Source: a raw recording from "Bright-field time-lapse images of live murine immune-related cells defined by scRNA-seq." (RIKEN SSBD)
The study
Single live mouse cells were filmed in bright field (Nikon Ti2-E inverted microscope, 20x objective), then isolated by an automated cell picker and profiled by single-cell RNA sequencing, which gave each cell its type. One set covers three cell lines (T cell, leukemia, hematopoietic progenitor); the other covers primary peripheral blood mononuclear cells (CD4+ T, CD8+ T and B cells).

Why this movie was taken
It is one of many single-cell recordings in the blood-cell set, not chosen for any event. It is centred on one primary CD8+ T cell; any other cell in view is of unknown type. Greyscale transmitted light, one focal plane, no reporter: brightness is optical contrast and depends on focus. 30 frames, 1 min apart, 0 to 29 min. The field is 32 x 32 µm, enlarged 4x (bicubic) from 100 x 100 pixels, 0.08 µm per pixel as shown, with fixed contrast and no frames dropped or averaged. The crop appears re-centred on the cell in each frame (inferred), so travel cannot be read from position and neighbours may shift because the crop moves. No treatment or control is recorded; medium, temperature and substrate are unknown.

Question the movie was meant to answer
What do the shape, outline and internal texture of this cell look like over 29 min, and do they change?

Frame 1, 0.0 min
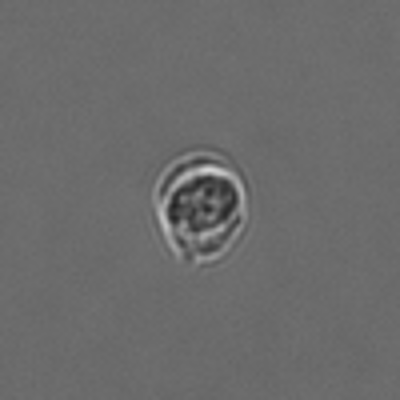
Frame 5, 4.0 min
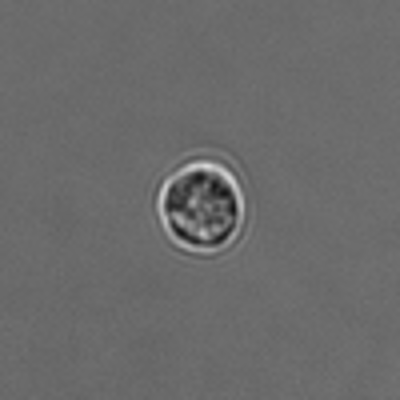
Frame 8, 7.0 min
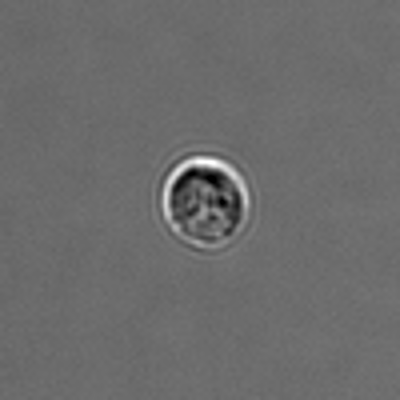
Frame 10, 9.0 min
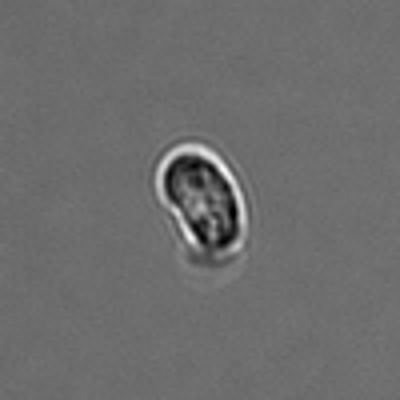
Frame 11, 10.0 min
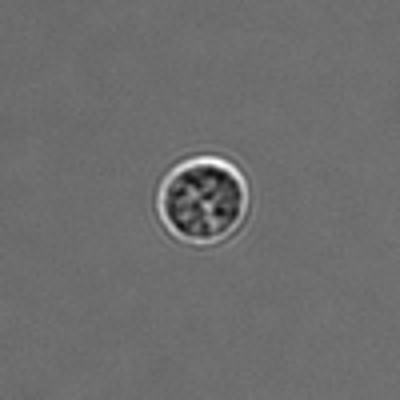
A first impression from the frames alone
A smooth, cell-sized translucent disc becomes a streaked sheet within a minute and then disappears. Seen: at 0-2 min a second rounded, textured outline about as wide as the T cell overlaps it and shifts with it. At 3 min its smooth edge is replaced by ragged streaks meeting at a corner of the T cell, and at 4 min nothing is visible. Inference: a second cell simply detaching or leaving focus should blur or move off as a disc, not turn into streaks anchored at one corner. Candidates are a cell ghost or very large vesicle that collapses on the T cell, or a thin circular lamella of the T cell itself that crumples into ruffles as it is drawn in. Because the hidden edge can be followed across the T cell, a separate body above or below fits 0-1 min best, but the streaks at 3 min fit the T cell's own membrane better. No single explanation in the notes covers both.

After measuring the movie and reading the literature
Translucent twin is probably a blended double exposure
The see-through disc beside the T cell is most likely the same moving cell caught in two pictures taken at different moments and averaged together, rather than a second cell, a cell ghost or a membrane sheet.

A T cell can move several micrometres between two pictures of a scan. That probably explains this movie's first minutes better than a companion body does. The decisive check, the raw tiles, is not available, and the record mentions no tiling.

What is seen: in frames 1-3 a second textured disc of the cell's own size overlaps it, offset by 1-3 um, and frame 4 shows ragged streaks. But a smooth disc is back at 5 min and faint at 6 min. A body that collapsed at 3 min could not do this. The T cell itself is also faint then, with upper-rim contrast of 78-100 in frames 1, 2, 3 and 6 against a later median of 144.

The main evidence is in the empty background. Its pixel noise is below 0.90 of the later level in all of frames 1-6 and in no other frame of 30. No cell, vesicle or lamella can quiet the noise of empty medium; averaging exposures does. The quieting is graded from top to bottom and fits a simple ramp. Weights predicted from background alone fall in the same order as the twin's share of rim contrast in 5 of 5 fitted frames: 0.44, 0.39, 0.29, 0.18, 0.09 against 0.37, 0.27, 0.17, 0.10, 0.05. Both fall with time, so the order alone is modest support. The ramp's drift implies that the cell travels down the dish with the twin behind it, as an earlier exposure should be.

Several results are less tidy. A same-instant copy would share the cell's texture, and my test finds such copies in 14 of 14 simulations but not in real frame 2. It finds only 5 of 13 blends of frames a minute apart, so two moments of one cell remain possible but are not proved. Fading of the main cell follows the predicted weights only loosely, and every measured share is below prediction. Focus may contribute.

Among five other movies, one shows a clear twin where noise falls (plate2_13) and one is ambiguous (plate5_28). One has low noise with a round cell and no clear twin (plate7_63), and two have neither. Some low-noise frames of plate2_13 show no distinct twin.

Frame 4's streaks are probably the same cell, ruffled or elongated at another moment; this is inferred, and its simulation was only rough. Blending of overlapping tiles is standard (MIST), so nothing biological is left as new. Averaging of the raw data could produce the whole disc. The caution applies to low-noise frames in the movies counted here: shape and texture there may mix two moments.

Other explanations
A real second cell above or below, with the crop also inside a blended zone (about 4%): fits the cell-sized outline and the failed texture match. Against: the outline weakens in step with the background-derived weight in 5 of 5 frames, and the main cell is faint too. A second cell without blending cannot explain the noise.

Cell ghost or giant vesicle collapsing (about 1%): fits disc then streaks. Against: a smooth disc is back at 5 min.

Thin lamella drawn in (about 1% for the disc): fits streaks at one corner. Against: the hidden edge runs across the cell, and the disc returns. A real ruffle or tail may contribute to frame 4.

Focus drift, reflection or plain motion blur (about 1% together): focus may add to the fading, but none of these lowers empty-background noise along one axis.

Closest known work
PMC5504007 (MIST; opened) is the nearest: it builds time-lapse mosaics from overlapping tiles and applies linear or non-linear blending in overlaps, citing a paper on mosaics of scenes with moving objects. Same mechanism; the passages read do not show doubled immune cells. Nothing biological is left as new; only the use of background noise to spot blended frames in this dataset was not seen in the passages read.

PMC11512480 (vEMstitch; opened): linear weighting of overlaps, and ghosting where tiles do not match. Same appearance, but from distortion in electron microscopy.

PMC4732040 (not opened; abstract): ghosting from moving foregrounds in stitched surveillance video.

PMC11520405 (not opened; abstract): immune cells can exceed 10 um/min, so a shift of about 3 um within a scan is plausible.

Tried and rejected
Texture match: no peak at the expected shift in frames 2-3; the controls then showed that a same-instant copy would have been found (14 of 14), so that version is rejected.

Contrast-sum rule: only loosely met.

Rim fits: the circle search failed in frame 4, and frame 5 was not fitted. Arcs overlap the main rim in frames 1 and 6. Saturation makes the clean-frame contrast a lower bound.

Ramp weights come from a shared-width fit; noise averages over a whole frame give lower weights (0.36, 0.32, 0.24, 0.15, 0.09), in the same order.

My earlier count of 2 of 5 movies with a twin is narrowed to 1 clear and 1 ambiguous. plate2_13 falls to 0.64, below the two-exposure floor of 0.71; it has noise gradients on both axes, so a tile corner with more exposures is a possible reason, untested.

Noise in main frames 29-30 was contaminated by the neighbour. A folder other6, not opened by me, is not counted.

